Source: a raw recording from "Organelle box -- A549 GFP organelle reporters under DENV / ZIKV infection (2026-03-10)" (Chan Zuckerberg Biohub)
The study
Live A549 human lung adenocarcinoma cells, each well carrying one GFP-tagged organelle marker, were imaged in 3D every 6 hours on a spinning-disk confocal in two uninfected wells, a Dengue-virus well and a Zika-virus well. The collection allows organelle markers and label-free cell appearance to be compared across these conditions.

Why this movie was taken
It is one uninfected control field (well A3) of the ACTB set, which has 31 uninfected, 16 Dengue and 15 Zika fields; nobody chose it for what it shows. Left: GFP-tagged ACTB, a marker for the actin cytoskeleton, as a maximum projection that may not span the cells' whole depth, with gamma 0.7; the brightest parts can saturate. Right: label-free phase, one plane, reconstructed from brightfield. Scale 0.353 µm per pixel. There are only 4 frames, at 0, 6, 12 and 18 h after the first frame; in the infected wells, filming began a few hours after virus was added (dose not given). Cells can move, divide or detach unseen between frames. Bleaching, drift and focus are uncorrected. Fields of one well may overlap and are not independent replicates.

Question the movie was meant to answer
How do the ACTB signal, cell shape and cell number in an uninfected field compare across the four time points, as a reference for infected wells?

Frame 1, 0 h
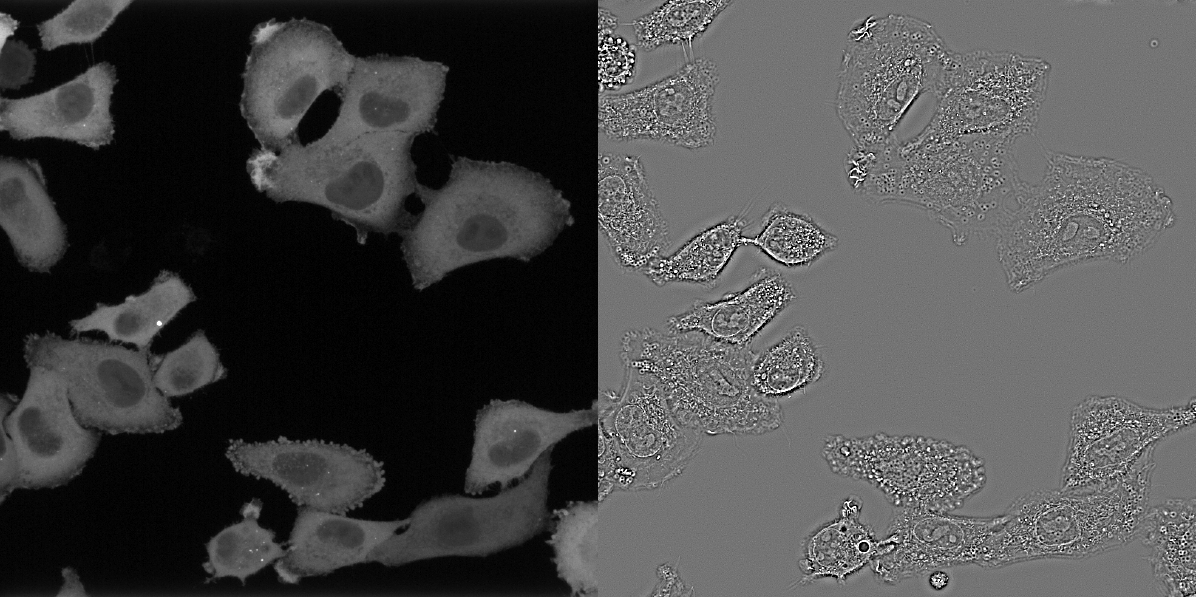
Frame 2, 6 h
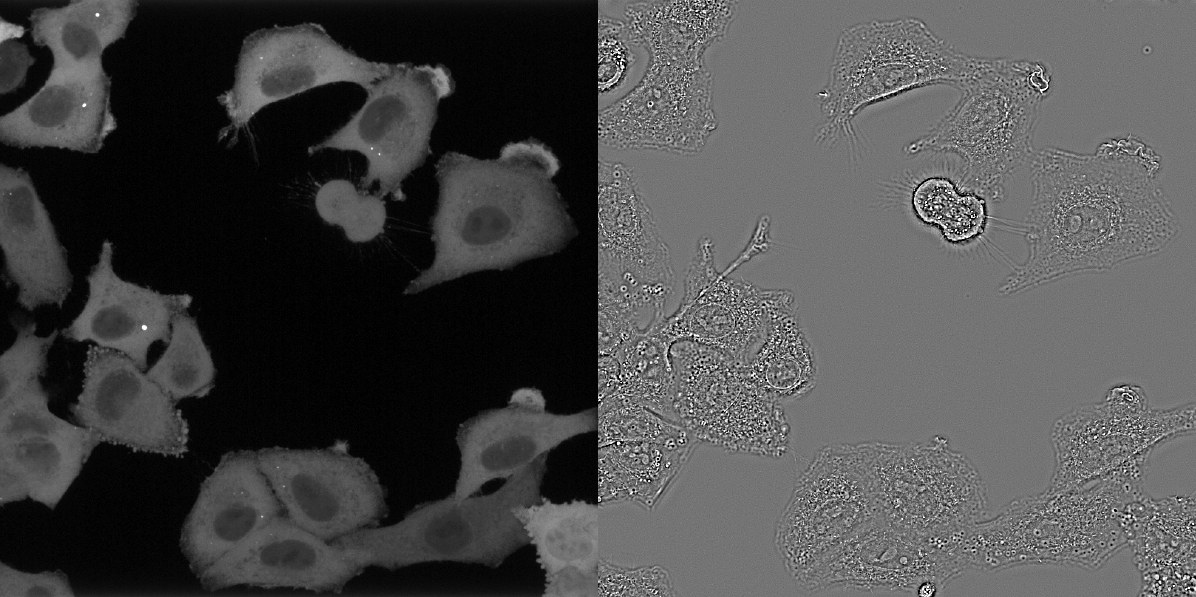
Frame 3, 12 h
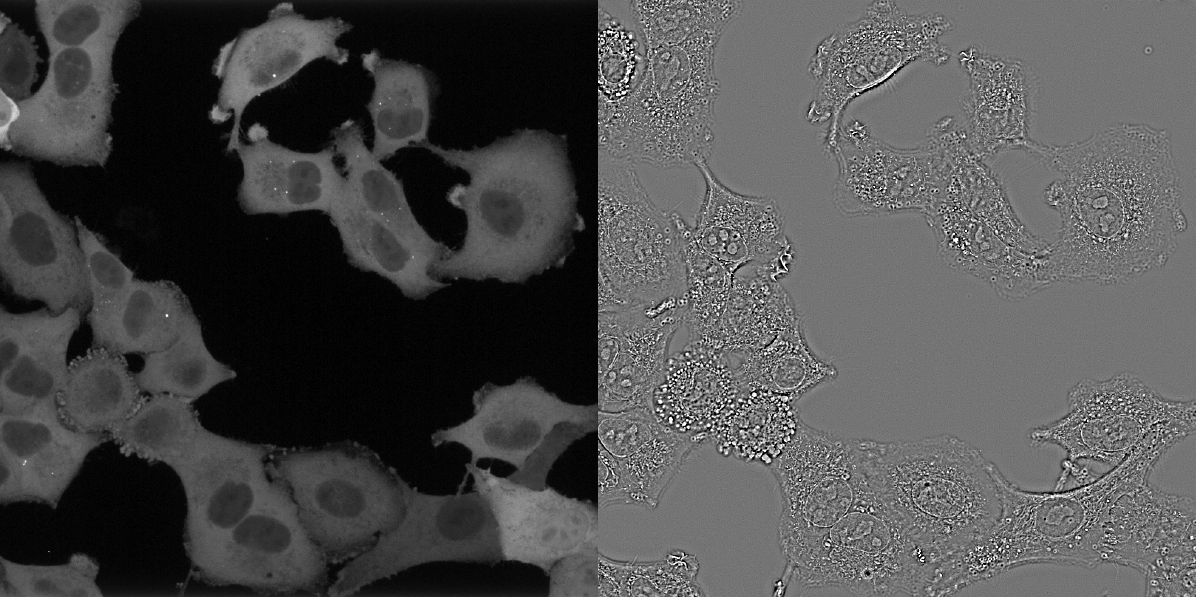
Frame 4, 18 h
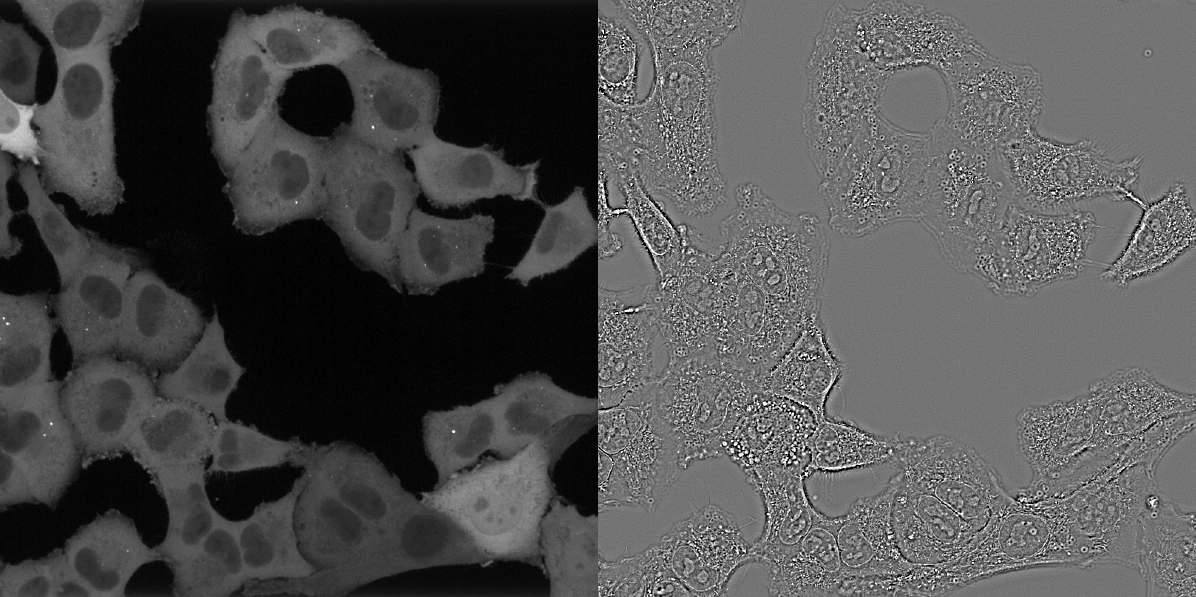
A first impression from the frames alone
A strongly ACTB-bright cell lacks the usual dim nucleus. Frames: the bright lower-right cell stands out at 0 h and 6 h. At 12 h and 18 h its nucleus is almost as bright as its cytoplasm and has darker nucleolus-like spots, while neighbouring nuclei are clearly dim. The notes measured a nuclear signal above 0.9 of cytoplasm, against about 0.6 in most cells. Known: exportin-6 exports actin with profilin, while free GFP diffuses into nuclei. Inference: export may be saturated or defective, or the tag may be cleaved or expressed from a different allele. The cell stays alive and spreads, so this could be a stable variant. The notes already raise it and record that equally bright cells in another field keep dim nuclei.

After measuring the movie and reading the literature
A few actin-reporter cells have filled nuclei
In lung-cancer cells carrying a green actin tag, five cells in two of six films show about as much green inside the nucleus as outside, not because they are brightest, perhaps because their green tag is no longer on normal actin, which the films cannot test.

The decisive tests (single z-slices, GFP blot, FRAP, junction sequencing) cannot be run here, and the edge-labelling test that could be run did not clearly favour my explanation. What follows separates what is seen from cause.

Seen. Tagged actin normally leaves a dark nucleus: 198 ordinary uninfected nucleus-frames have median nucleus/cytoplasm 0.59 and 95th percentile 0.74. The lower-right cell has 0.88, 1.04 and 0.97 at 6, 12 and 18 h, stable to ROI placement; 0 h is not testable. Nothing is saturated, and the dark spots in its nucleus match bodies in phase, so the light around them is mainly nucleoplasmic. A maximum projection could raise the ratio, but same-frame neighbours stay dark.

In all, five cells in two of six fields show this: two here and three in a field of the other uninfected well, two being cut by the frame edge. That compares with at least 56 ordinary nuclei at 12 h in four uninfected fields. None was clear in two other uninfected, one Dengue and one Zika field by eye; one Zika nucleus is intermediate at 0.81. Prevalence is not established.

The idea that unusual brightness overloads export fails. The second cell here is ordinary in brightness, and five equally or more strongly labelled cells keep ratios of 0.39-0.49.

Untested cause. The best guess, about even odds, is that most GFP in these cells is not on ordinary actin: free, truncated or mis-integrated tag. Even filling, faint holes at nucleoli and lack of stress fibres fit. Against it, these cells still outline ruffles, folds and fine fibres, an unpicked edge score overlapped with ordinary cells, and nucleolar contrast is no different from bright dark-nucleus cells. A partly functional fusion, a mixture, or a true export defect remain open. At 18 h a metaphase cell (0.41) lies where one flat cell (0.40-0.52) had been; that it is the same cell is inferred. Adjacency of flat cells in both fields hints at inheritance, with no lineage evidence.

No paper accompanies the record, which does not say how the tag was made. The nearest paper, PMC6694222, retains actin in nuclei by losing RASSF1A; a GFP-beta-actin knock-in study saw no diffuse tag (PMC7176289). I found no report of this subpopulation. Its use is as a caution: such cells should be flagged before nuclear or filament measurements with this marker.

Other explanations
1. Non-polymerising or misplaced but actin-containing fusion, or a mixture of normal fusion and free GFP: about 22%. For: edge labelling persists. Against: nothing specific. Images cannot separate it.
2. Intact fusion with defective export (exportin-6/profilin/RASSF1A): about 18%. For: its loss retains actin in nuclei (PMC6694222); edge labelling persists. Against: no evidence of more F-actin or changed behaviour; the ratio close to 1 in several cells is not specifically predicted.
3. Projection of cytoplasm over the nucleus, or focus: about 5%. For: the movie is a maximum projection, which can raise N/C, and single slices are missing. Against: sharp nucleoli matched in phase, visible rim, dark nuclei in same-frame neighbours.
4. Pre-mitotic, stressed or dying state: about 3%. One flat cell may enter mitosis (below), but A stays spread and flat for 12 h.
5. Export overloaded by expression: about 2%. Against: bright dark-nucleus cells, ordinary-level flat cell; Spearman -0.46 over 323 nucleus-frames (detector-biased).
6. Saturation or gamma: <1%.

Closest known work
Nearest: PMC6694222 (opened, passages): RASSF1A loss weakens XPO6-RAN and retains actin and profilin in nuclei. Same: more nuclear actin. Different: depletion of a factor, not sporadic cells of a reporter line.
PMC7176289 (opened, passages): GFP-beta-actin knock-in neurons; looked for aberrant or diffuse tag and saw none. Same failure mode considered; opposite finding.
PMC10226222 (opened, passages): mis-integration and off-target donor insertion in RPE1/HCT116; imaged fluorescent cells had the expected localisation; no ACTB.
PMC12346671 (opened, passages): donor design that reduces false-positive GFP from random integration; other gene.
PMC11037917 (opened, passages): mNG-ACTB iPSC pools and genotyped clones, filament/cortex signal.
PMC11263330 (opened, passages): diffusion of inert GFPs; no useful N/C value.
Left as new: only the description of such cells in this A549 ACTB-GFP set. That small free GFP fills nuclei is established knowledge.

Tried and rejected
Saturation and expression overload: rejected. ROI placement: rejected as cause by jitter. Projection: unlikely, not excluded (no z-slices).
Tests that did not help: unpicked edge enrichment overlapped; nucleolar contrast did not discriminate; absolute phase texture as nucleolus test had best shifts far from zero. The 13 automatic values above 0.78 were looked at: mostly cell borders, overlaps or subregions of dark nuclei, plus the one intermediate ZIKV nucleus. Automatic detection cannot find flat nuclei, so absence in other fields rests on viewing.

